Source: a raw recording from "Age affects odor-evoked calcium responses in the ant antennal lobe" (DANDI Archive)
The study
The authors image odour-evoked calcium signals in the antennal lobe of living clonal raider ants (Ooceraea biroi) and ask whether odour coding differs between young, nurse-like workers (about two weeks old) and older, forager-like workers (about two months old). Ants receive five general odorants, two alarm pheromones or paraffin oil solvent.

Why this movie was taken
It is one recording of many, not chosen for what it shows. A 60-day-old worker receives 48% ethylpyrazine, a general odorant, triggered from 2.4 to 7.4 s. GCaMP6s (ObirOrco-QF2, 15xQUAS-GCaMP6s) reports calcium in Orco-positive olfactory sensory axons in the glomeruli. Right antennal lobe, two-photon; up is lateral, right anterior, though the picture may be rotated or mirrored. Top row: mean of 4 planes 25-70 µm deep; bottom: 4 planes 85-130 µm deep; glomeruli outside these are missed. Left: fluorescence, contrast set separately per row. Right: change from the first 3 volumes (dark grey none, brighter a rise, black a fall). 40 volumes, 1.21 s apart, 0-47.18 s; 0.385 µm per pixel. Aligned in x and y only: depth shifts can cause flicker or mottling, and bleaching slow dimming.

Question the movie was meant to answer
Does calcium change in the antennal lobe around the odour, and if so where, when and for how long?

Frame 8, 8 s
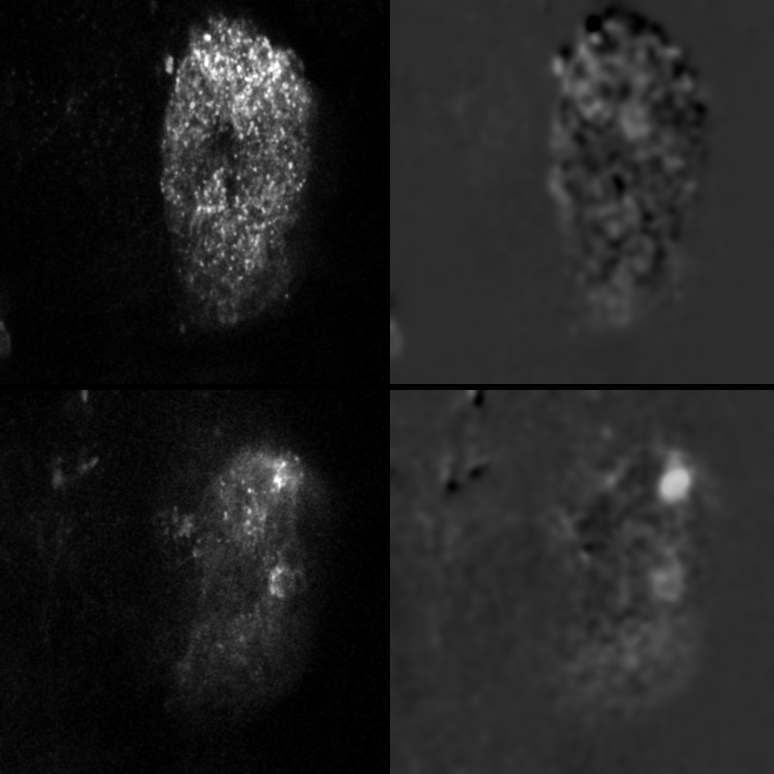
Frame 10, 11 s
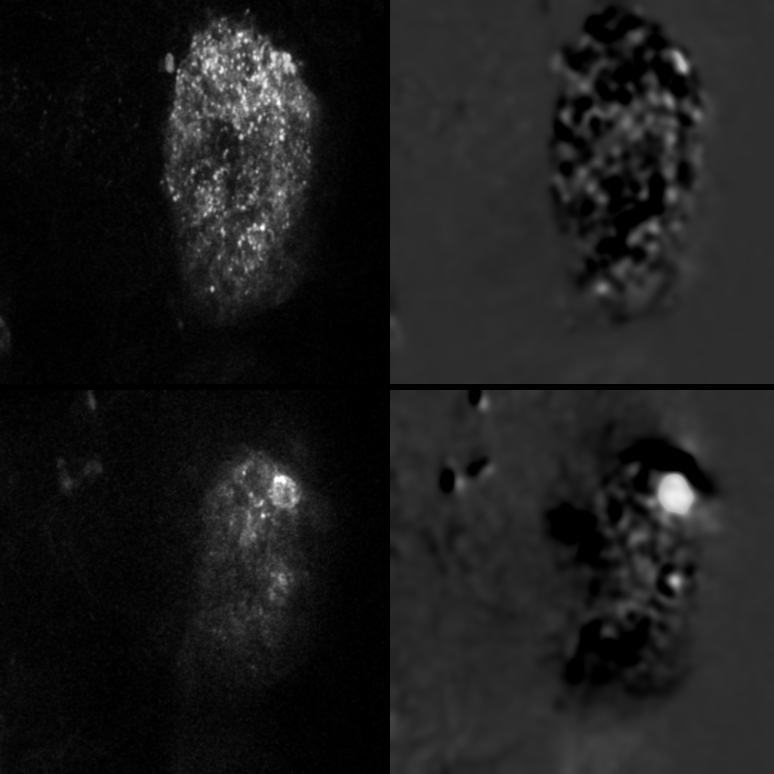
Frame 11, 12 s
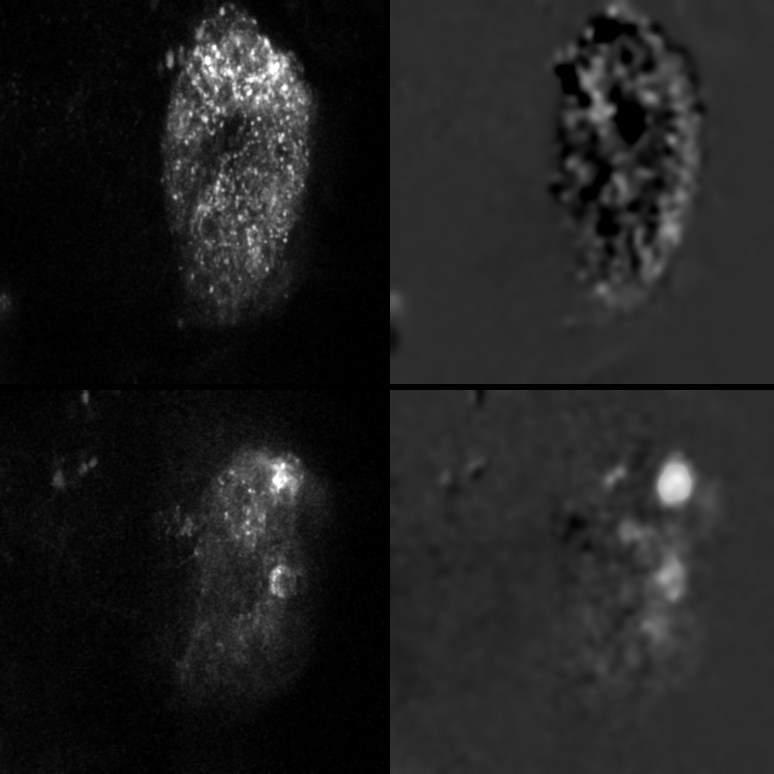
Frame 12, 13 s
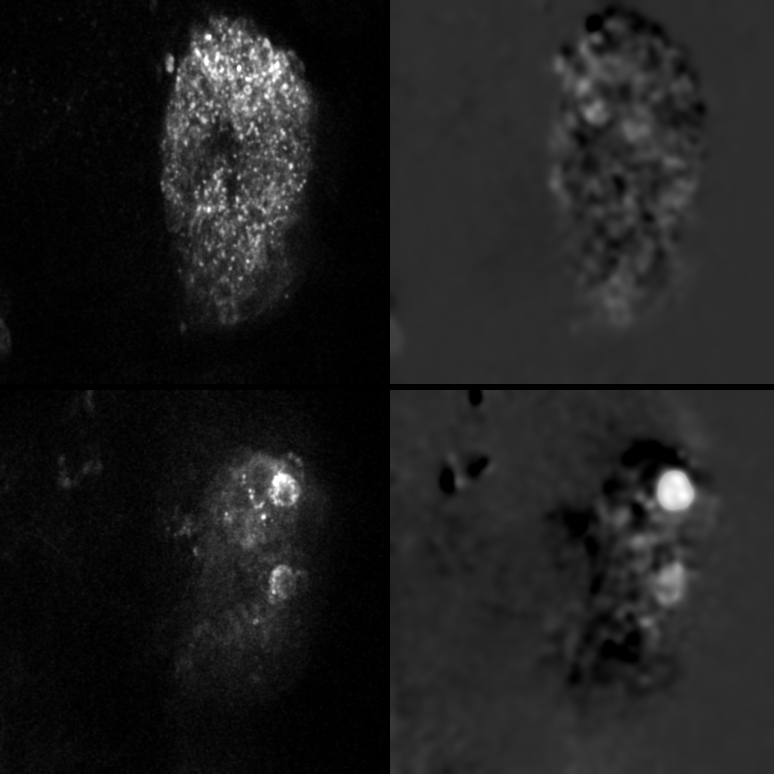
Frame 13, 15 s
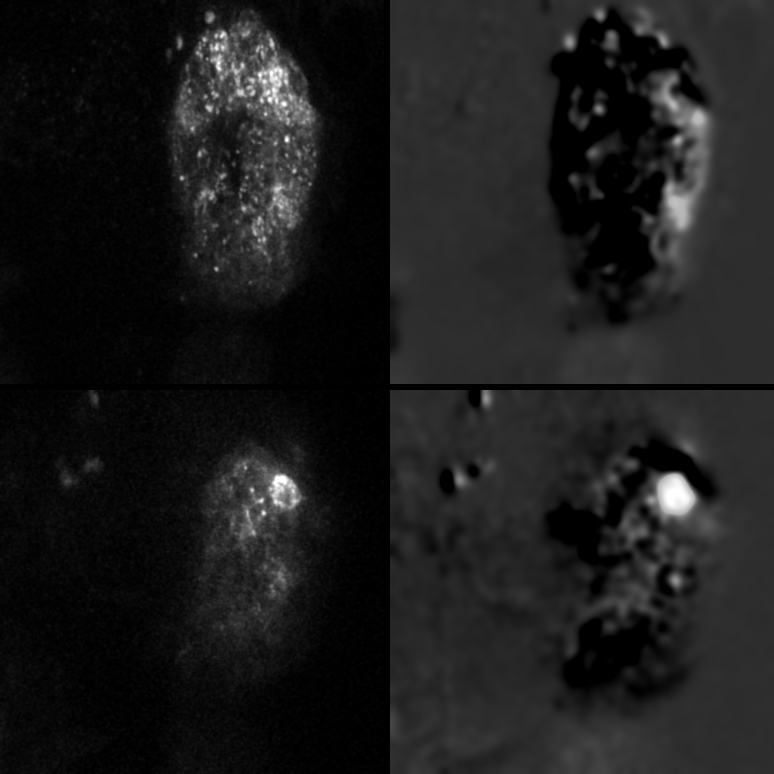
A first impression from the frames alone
Receptor axon calcium climbs for about 8 s after the 5 s odour trigger ends and barely declines in 40 s. Seen: the rise is faint at about 6 s, compact at 7 s, near 115% above baseline at 8 s and near 240% at 16 s. It is only about 15% lower at 47 s. It survives every brain shift and moves with the tissue at 45 s. Known: GCaMP6s usually fades within seconds after brief activity, so the sensor alone should not give a post-trigger climb and a plateau. Inference: vapour may linger at the antenna or stick in the sensillum lymph, the receptors may fire long after contact with the odour, or terminal calcium clearance may be slow. A near-static input would leave downstream neurons poorly informed about odour offset. Display saturation in the brightest terminals may hide part of the decay.

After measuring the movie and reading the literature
Ant smell signal stays high after odour trigger
In three of four recordings (two of three older ants), one patch of smell-nerve endings kept brightening for over 10 seconds after the 5-second ethylpyrazine trigger ended and still held 64-94% of its rise when filming stopped about 40 seconds after the trigger; why is untested, because the vapour at the antenna was not measured.

The tests that would settle the cause, a vapour trace at the antenna and sensillum recordings, cannot be run on these movies. What can be judged is the time course.

After a five-second ethylpyrazine trigger, one glomerulus at the anterolateral edge of the deep antennal lobe brightened and stayed bright. On never-saturated pixels, without depth-shift volumes, its rise was 1.23 at 9.5-13.4 s, 1.83 at 18-28 s and 1.47 at 41-47 s. Random lobe regions ended between -0.13 and 0.12. The first reader's 8 s climb is therefore somewhat short and the 15% loss is 20-24%; display clipping of up to 36% of pixels hid part of the decline but did not make the plateau.

A late rise and a slow decline appear in three of four ethylpyrazine movies and two of three ants: a repeat in the same ant kept 94% of its mid level and ant B 64%. Ant C showed no counterpart in these planes. Each image averages four planes 15 µm apart; this can blend glomeruli with different timing and dilute amplitude, though it is unlikely to make the plateau alone. The clip ends at 47 s, so recovery is unseen.

Comparisons are thinner than they first seemed. A second glomerulus in the main recording falls to 0.35 of its mid level, but that is one recording. Three 3-hexanone regions fall to 0.21, 0.28 and 0.52 in one young ant; the slowest nears ant B, and some of the fall may be bleaching. The same-ant pheromone control lost its decline on normalisation and is dropped.

The rise after the trigger is ordinary in part. Onset is as late as 8.5 s in ant B, after the trigger ended, and the authors take their peak from frames 9-14. I favour late, lingering odour on a sensitive receptor class with little-adapting terminal calcium, as seen in flies under continuing odour, at about one in two. A receptor that releases its ligand slowly is the main rival; fly response durations do not follow measured vapour duration. Slow calcium clearance is less likely, since the signal still rises after 13 s in three of three responding movies. All of these mechanisms are inferred.

The source paper plots time courses only for six glomeruli that ethylpyrazine does not excite. The nearest paper opened, PMC5696509, reports slow, neuron- and odorant-specific responses in flies. What is left is a longer example in an ant, without a vapour trace: a new case of a known kind. Poor offset information for downstream neurons was not tested.

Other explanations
1. Slow receptor deactivation or ligand unbinding after clean air returns, about 30%. For: one glomerulus; fly precedent independent of PID. Against: does not by itself explain onset as late as 8.5 s.
2. Slow calcium clearance in these terminals, about 12%. Against: clearance alone does not give a rise lasting past 13 s in 3 of 3 movies. Untested: no other odour excites the same glomerulus here.
3. GCaMP6s kinetics or sensor saturation alone, about 4%. Against: regions of like size (dF/F 1.7-2.4) fall to 0.21, 0.28 and 0.52 of mid level in 3-hexanone. Weakness: different ant, age and odour, one movie, and its slowest region nears ant B.
4. Display, motion, focus, bleaching or plane averaging alone, about 4%. Against: never-saturated pixels, depth filtering, null regions, and two movies with 39 and 40 good volumes of 40. Blending of glomeruli across planes is not excluded as a contributor.

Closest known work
Nearest: PMC5696509 (opened, passages): fly receptor neurons, 99 odorants, with PID. Same: neuron- and odorant-specific slow responses, not back to baseline in 15 s, not explained by PID duration. Differs: fly antenna, 1 s pulses. Left as new: only the case, an ant receptor-axon glomerulus and ethylpyrazine followed to about 40 s after the trigger, without PID.
PMC5960692 (opened, passages): prolonged calcium in fly receptor axons after PID-checked offset; most glomeruli return within 20 s.
PMC6581506 (opened, passages): receptor-axon calcium sustained while odour continues for 2 min.
PMC2841603 (opened, passages): Camponotus projection neurons, some maxima after the stimulus and prolonged tonic parts; 1 s odour.
PMC3499765 (opened, passages): fly response timing depends on receptor type.
PMC11265976 (source, opened in part): slower 3-hexanone decline in one glomerulus.
PMC13733831 (opened, abstract only): spontaneous pupal activity.

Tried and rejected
Tracked ROI: chases the brightest spot and inflates dF/F; dropped. First peak finder chose edge fibres or moving spots in ant C and in the 4-methyl-3-heptanone movie; not used.
Dropped after the check in a check: the fall of the second glomerulus under 4-methyl-3-heptanone. It is -0.04 of mid level raw but 0.76 lobe-normalised, since that lobe itself falls by 0.34 with many depth shifts.
Lobe-normalising the 3-hexanone control removes its decline (late/mid 0.62, 0.98, 1.18), but the lobe there responds as a whole (+0.31 at 18-28 s), so it is no bleaching reference; bleaching there (-0.14 late) may speed the apparent fall.
Weakened: equal baselines (436 and 439) in two trials of the same ant suggest recovery, but trial order and interval are not given.
Change-map correlation with the early map falls to 0.83 in the main movie (0.98 and 0.96 in the repeats), as expected from its depth motion.
Ant C fibre: one movie, no solvent control, only 1 of 3 baseline volumes good. The 2023 alarm-glomerulus paper (ref 18) was not found.

